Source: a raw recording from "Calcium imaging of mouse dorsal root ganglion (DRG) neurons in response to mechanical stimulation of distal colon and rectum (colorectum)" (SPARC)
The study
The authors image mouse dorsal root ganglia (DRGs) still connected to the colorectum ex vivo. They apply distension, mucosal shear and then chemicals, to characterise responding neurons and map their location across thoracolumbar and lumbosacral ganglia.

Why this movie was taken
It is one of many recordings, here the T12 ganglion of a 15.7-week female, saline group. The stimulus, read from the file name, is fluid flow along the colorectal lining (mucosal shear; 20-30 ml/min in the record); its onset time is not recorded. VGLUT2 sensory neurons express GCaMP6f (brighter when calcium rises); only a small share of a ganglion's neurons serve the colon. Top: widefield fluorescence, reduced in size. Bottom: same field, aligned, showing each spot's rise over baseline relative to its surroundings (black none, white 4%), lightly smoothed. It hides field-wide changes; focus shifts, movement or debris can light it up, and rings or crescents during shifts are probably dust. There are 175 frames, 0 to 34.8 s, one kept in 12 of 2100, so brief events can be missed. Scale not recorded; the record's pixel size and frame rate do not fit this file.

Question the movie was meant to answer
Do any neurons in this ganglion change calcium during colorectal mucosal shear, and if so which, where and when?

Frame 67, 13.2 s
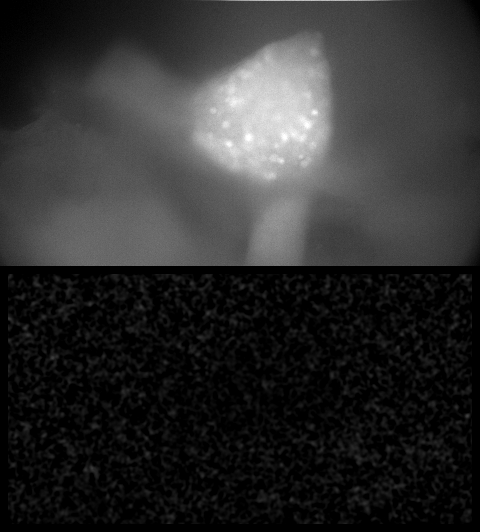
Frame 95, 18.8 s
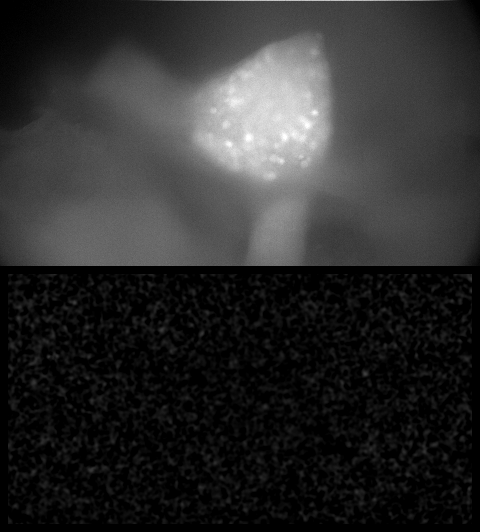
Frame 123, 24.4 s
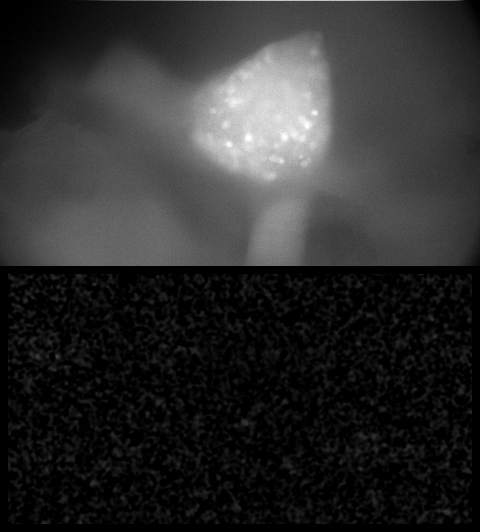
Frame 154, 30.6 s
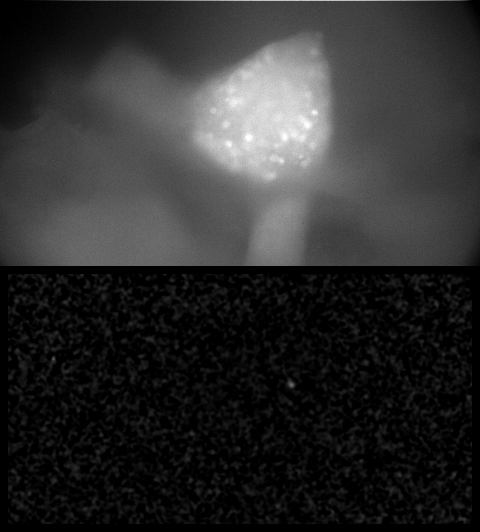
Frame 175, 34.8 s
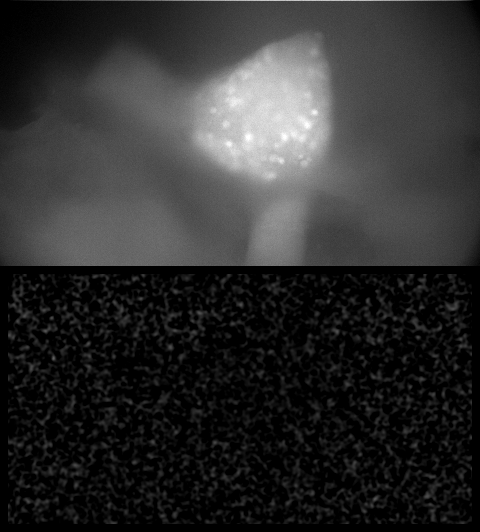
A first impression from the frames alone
The clearest calcium rise begins as the pulsing stops and climbs more slowly than it falls. Seen: the rhythmic movement ends at about 27.8 s. This spot appears at 28.4-28.8 s, grows through 29.8, 30.6 and 31.8 s, is still strong at 32.8 s, is faint at 33.8 s and absent at 34.8 s. Established: a short burst normally gives a fast GCaMP6f rise and slower decay. Inference: a ramp of over 3 s followed by a drop of 1-2 s suggests discharge that builds up and then stops sharply, for example an off response to flow ending, release from flow-induced inhibition, or an ending driven as the colorectum relaxes. The tissue is nearly still, so movement is a poor explanation. A spontaneous burst cannot be excluded with one trial, and a rolling baseline or the noisier end of the record could shorten the apparent decay.

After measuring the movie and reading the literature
One neuron brightens just after gut pulsing stops
In one recording of a mouse sensory ganglion attached to the gut, one nerve cell became about 3% brighter for roughly five seconds, starting within a second of the end of rhythmic movement that probably marks fluid flow, but a single event cannot show that stopping the flow caused it.

First the limits: this is one event in one cell in one shear recording. The needed test, repeated flow with logged valve times, could not be run, since all four other movies opened are distension recordings.

The movie asks whether T12 sensory neurons change calcium while fluid flows through the attached colon. Rhythmic tissue movement from about 6.0 to 27.8 s is my proxy for flow.

The observation is right. One soma-sized spot inside the bright cluster rises after movement ends. In raw fluorescence it goes from -0.27% to +2.70%. None of 353 other grid spots rises by even 0.8% in that period. It is visible without alignment and unsaturated, while the tissue is still and sharpness unchanged. Keeping one frame in 12 cannot create a five-second event, but hides single spikes. Calcium reaches a quarter of peak at 28.4 s, peaks at 31.8 s and is half down at 33.6 s. Rise is 2.0 s and fall 1.0 s; the intervals overlap, with 92-97% bootstrap support for the asymmetry.

The kinetic reading is only partly right. A single brief burst with slow decay is excluded (chi2 147 against about 29). Steady drive from 28.2 to 32.9 s, with a 0.94 s decay, fits as well as ramping drive. That decay comes from the width the authors report, not from this cell; with a 0.5 s decay a ramp would be preferred. So a sustained discharge with an abrupt stop is the fair description, and build-up is optional.

Whether flow ending caused it cannot be told. For: the lag is 0.4-0.8 s and it is the movie's largest event. Against: release from suppression predicts dimming at flow onset, yet the cell's decline begins before movement and mostly reflects a bump at 2-4 s. Other cells have events unrelated to flow edges, one in mid-flow with the ordinary fast-rise, slow-fall shape, another before flow. The candidate has one weak event in the distension movie, without graded response. With three to five onsets in 35 s, chance places one in that second about one time in eight to ten; my censuses are too insensitive to firm this up. A contraction or valve-related pressure change remains possible, although no displacement marks the start or end.

The nearest paper opened, PMC6513768, describes sustained firing summating and decaying within 1-2 s, which makes the shape ordinary. Neither it nor the source paper mentions flow-off units in the text read. What remains new is only the timing of one event: real, well isolated, and of unproven cause.

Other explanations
1. Off response or release from inhibition tied to flow ending, about 20%. For: lag 0.4-0.8 s; only 1 of 354 spots rises then and it is the largest event. Against: one trial; valve time unknown; the pre-flow to flow decline starts before movement, so the predicted suppression is not supported; no precedent found.

2. A second mechanical step after flow (valve closure, residual pressure), about 10%. For: fitted duration 4.7 s resembles the lab's 5 s steps. Against: no displacement at 28.3 or 33.2 s; no graded distension response in this cell. Luminal pressure was not available.

3. Motion, focus, illumination or display artefact, under 5%. Against: raw unaligned pixels show it; it is confined to one soma; the ~0.1 px x offset persists after the signal falls; correlation with sharpness -0.05. A late field-wide deviation from 33 s overlaps the fall, but also occurs in the distension movie, and the local ratio cancels shared drift.

4. The first reader's build-up of discharge: allowed, not required. Constant drive fits equally at tau 0.94 s; which wins depends on tau, which was not measured in this cell.

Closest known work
Nearest: PMC6513768 (opened in part). Same group, GCaMP6f method and stimuli, L5-S1 ganglia; indicator returns to baseline in 1-2 s and summates above 0.5 Hz, so sustained firing giving a plateau and a 1-2 s fall is expected. Differs: responders during flow; no post-flow response in the text read. Left as new: only the timing of one event after flow, in T12, cause unproven.
PMC7991386 (opened): same preparation including T12; no off response described.
PMC6288476 (opened at passages): review; mucosal afferents give a brief burst to stroking and are rare (4%) in the colon; muscular-mucosal units absent from the splanchnic supply; muscular units respond to contraction, a plausible driver here. No off response in the passages.
PMC3791392 (opened at passages): calcium in mouse colonic spinal afferent endings during stretch with contraction blocked; no flow-offset test found.
Phasic colonic afferents firing at the end of distension are a recalled lead only; searches found no source. Absence from my searches is weak evidence.

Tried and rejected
Movement, focus and display artefact: rejected with shift, sharpness, unaligned raw pixels and two spot nulls, 287 and 353 spots.
Instant-rise burst: rejected by fit.
Suppression by flow: a check's 0-6 s versus 6-28 s difference (+0.57%) looked supportive, but a check shows the decline begins before movement; withdrawn as support.
First field-wide motion metric found no active frames although pulsing is visible; discarded for regional gradient flow, which detects it.
Off events in three other distension movies: inconclusive; I only inspected the top six spots per movie, many of them following step-locked focus and movement changes.
Event censuses are insensitive: a check found this cell, (119,265) and a slow drift at (159,278); a check's coarse grid found this cell and a marginal spot at (171,247), 7.6 s, missed (119,265) and (143,318), and found none of the visible events in the distension movie. They cannot fix an event rate.
Raw data: one frame in 12 was kept and the image reduced. This cannot invent a 5 s event in one soma, but single spikes and onset finer than 0.2 s are lost, and temporal smoothing in my kinetics slightly lengthens both rise and fall. Widefield imaging may mix in another depth; a single soma is inferred from size.

